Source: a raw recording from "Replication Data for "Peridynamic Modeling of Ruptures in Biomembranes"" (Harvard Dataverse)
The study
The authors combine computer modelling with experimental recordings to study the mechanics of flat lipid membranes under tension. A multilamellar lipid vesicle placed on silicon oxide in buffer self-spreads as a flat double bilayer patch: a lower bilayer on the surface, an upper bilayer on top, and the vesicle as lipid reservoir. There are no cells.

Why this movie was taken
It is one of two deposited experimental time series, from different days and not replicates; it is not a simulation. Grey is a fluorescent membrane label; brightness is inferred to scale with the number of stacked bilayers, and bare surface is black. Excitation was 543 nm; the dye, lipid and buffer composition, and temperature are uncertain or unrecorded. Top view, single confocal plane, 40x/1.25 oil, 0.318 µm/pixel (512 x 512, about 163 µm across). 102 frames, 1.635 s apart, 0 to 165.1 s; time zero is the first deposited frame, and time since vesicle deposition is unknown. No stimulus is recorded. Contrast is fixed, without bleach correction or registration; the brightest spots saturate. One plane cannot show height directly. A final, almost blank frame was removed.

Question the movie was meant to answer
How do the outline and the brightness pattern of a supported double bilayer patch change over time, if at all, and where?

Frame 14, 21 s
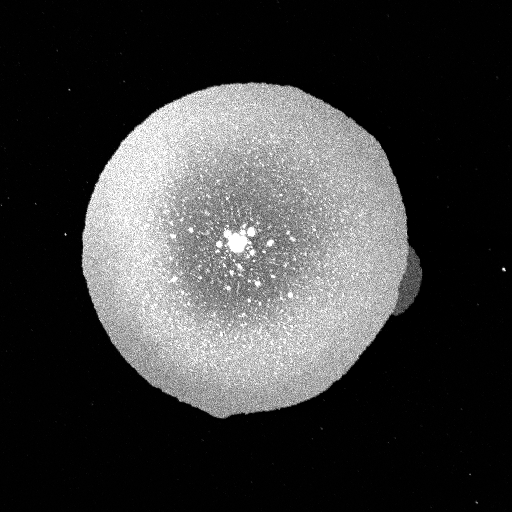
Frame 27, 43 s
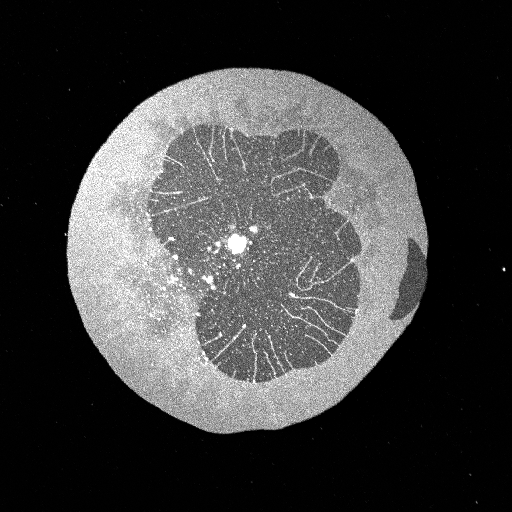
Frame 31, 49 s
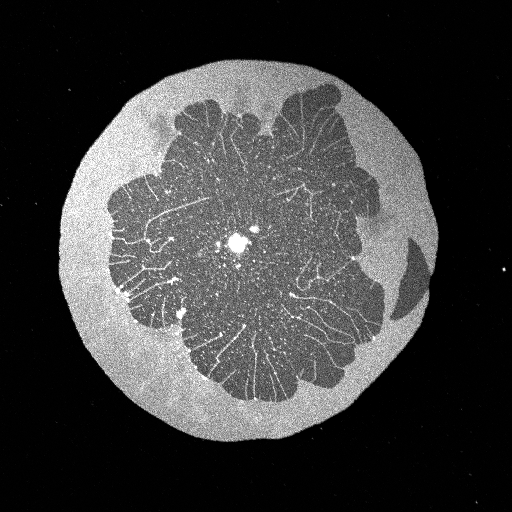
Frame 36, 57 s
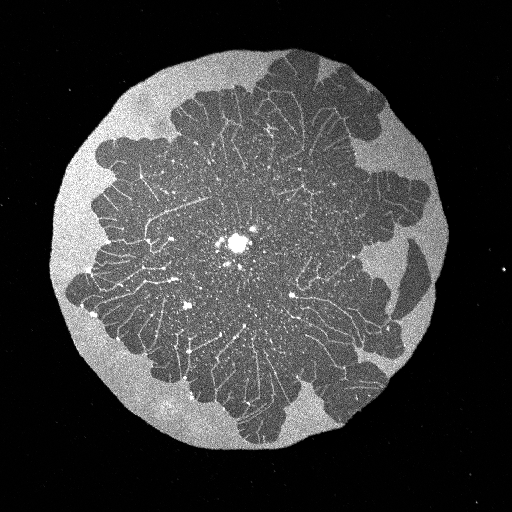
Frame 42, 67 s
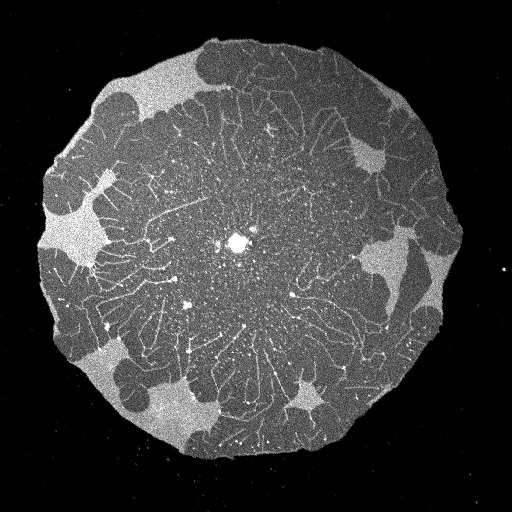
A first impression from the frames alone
The smooth dim zone becomes blotchy across the patch as soon as the pore appears, ahead of the pore edge. Seen: until 33-36 s the dim zone around the vesicle fades smoothly outward. In the first ruptured frame (37.6 s) its border is already ragged on sides the pore has not reached, and by 41 s dim finger-like blotches surround the pore inside still-intact double bilayer. Inference: the dim zone probably reflects membrane spacing, such as a trapped water film or a different stand-off from the reflecting oxide, and the sudden tension drop lets that film break into pockets. Dye redistribution by diffusion alone should smooth the border, not roughen it. The notes do not explain these blotches.

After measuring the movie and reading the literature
Dim membrane zone breaks into blotches at rupture
In one recorded tear of the upper of two stacked membranes, the smooth dim halo around the lipid reservoir spread outward into dim fingers and patches while the missing light came back, suggesting that the membrane there was optically hidden rather than short of dye.

The observation holds for the one rupture available (1 of 1). The test that the proposed cause needs, membrane height, cannot be run on a single plane, and the second movie has no central halo to test.

Before the patch tears, the vesicle sits in a dim halo that fades smoothly outward. In the frame where the upper bilayer first opens, the halo border becomes ragged on sides the pore has not reached, and then turns into a ring of dim fingers and islands in membrane that is still double. Texture is steady through frame 23 and about doubles by frames 25-26. Frame 24 catches the onset part-way down the image. "Ahead of the pore" therefore means ahead in space; no lead in time is resolved.

The lower bilayer uncovered by the pore is nearly uniform, so the dimness belongs to the upper bilayer, which gives a quarter of a bilayer's light near the vesicle and a full share beyond about 33 um. Either that lipid lacks dye, or its light is partly lost.

The border moves from 87 to 133 px in four frames, near the path expected if the upper membrane rolls over the patch edge, then lags. Much of the pattern could thus be carried halo, under either reading. Two measurements speak against simple carriage: texture matching gave very small shifts, though it was biased to zero, and some late blotches hardly move.

The light budget favours hidden light. From frame 23 to 32 total fluorescence rises 8-9% as the halo's deficit disappears. Membrane area changes by -2.6% to +1.9% depending on threshold, too little to explain it. A fit needs the halo deficit at nearly full weight (0.94), and converting double to single layer adds almost nothing. Bright rings and the exposed lower layer show no common gain increase. Summing and shading correction could distort the size of the rise, but it is present in raw sums at 4.8%. Laser drift of 2-3% remains a caution. The other movie lost about 3% at rupture, but it differs in sample and rupture type.

The best reading is that the upper bilayer was optically hidden, most simply by separation, and that rupture swept the zone outward unevenly before it settled. Quenching or tension-dependent brightness would fit the same budget. The first reader's spacing idea is favoured; a film broken in place by a tension drop is not shown.

The nearest opened paper, the source PMC5102442, cites water-layer thickness as a suspected influence but does not describe the halo, its break-up or the light recovery. The 2010 founding paper was not accessible and may.

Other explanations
1. Dye-poor lipid simply carried outward, about 20%. FOR: border follows predicted membrane motion; dim blotches persist for several frames at upper signal about 0.5-0.6. AGAINST: a real dye deficit should remain in the total, yet about 12-13k of 14.7k units return. At the least favourable threshold (area +1.8%) light per area still rises about 7% (153.1/171.2 to 166.6/174.2).
2. Upper-layer brightness changed by quenching, packing or tension without a water pocket, about 15%. FOR: also reversible, and equally compatible with the light budget. AGAINST: no direct test exists; optical interference would itself depend on spacing.
3. Partial loss of upper membrane (unresolved mesh), about 3%. FOR: intermediate brightness. AGAINST: halo is stable for 36 s, total light rises, and resolved pores have sharp single-layer edges.
4. Artefact of bleaching, focus, display or scan, about 2%. FOR: scan order shapes frame 24. AGAINST: raw-pixel texture doubles and persists for several frames; background is constant. A focus shift was not tested directly, but the exposed lower layer and bright rings show no common jump.

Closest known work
Nearest opened: PMC5102442. Same: system, rupture of the distal bilayer, tank-tread rolling, pinning, and variable water-layer thickness as a suspected factor. Different, and left as new: the central dim halo, its break-up into blotches within the scan in which the pore appears, and the return of its light. Not opened: Gözen et al. 2010 Nature Materials 9:908 (10.1038/nmat2854; no PMC copy found), known here only through PMC5102442, which credits it with water-layer differences between regions and the viscous-fingering analogy; it may already describe dim regions. Gözen et al. 2013 Soft Matter 9:2787 (not opened): pore repair and reversal of pinning. PMC10662142 (search abstract only): viscous fingering in blisters of MoS2 multilayers; similar confined-film idea, different material. PMC9733850 (search abstract only): buckling delamination of stacked lipid bilayers under compression; different drive, no tearing sheet.

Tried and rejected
PIV on band-passed texture: pre-rupture pair scattered as widely as later pairs and matches sat near zero shift, so not used, although its values (0.1-1.0 px/frame) go against transport. Single-blotch centroids: several nearly fixed in frames 28-31, for example (161,131) to (160,130), but local membrane speed beside pinned pore edges is unknown, so this does not separate pockets from dye. Blotch count did not separate frames before and after; it picks up noise in the halo. Clipping: 5.8% of bright-ring pixels at 255 (mean 198, sd 31); a Gaussian estimate puts the hidden light near 0.2%, too little for the rise. Threshold sweep, conversion-bias fit and gain check: a check. Searches for trapped films, blisters, fingering and protocell work found no matching report.

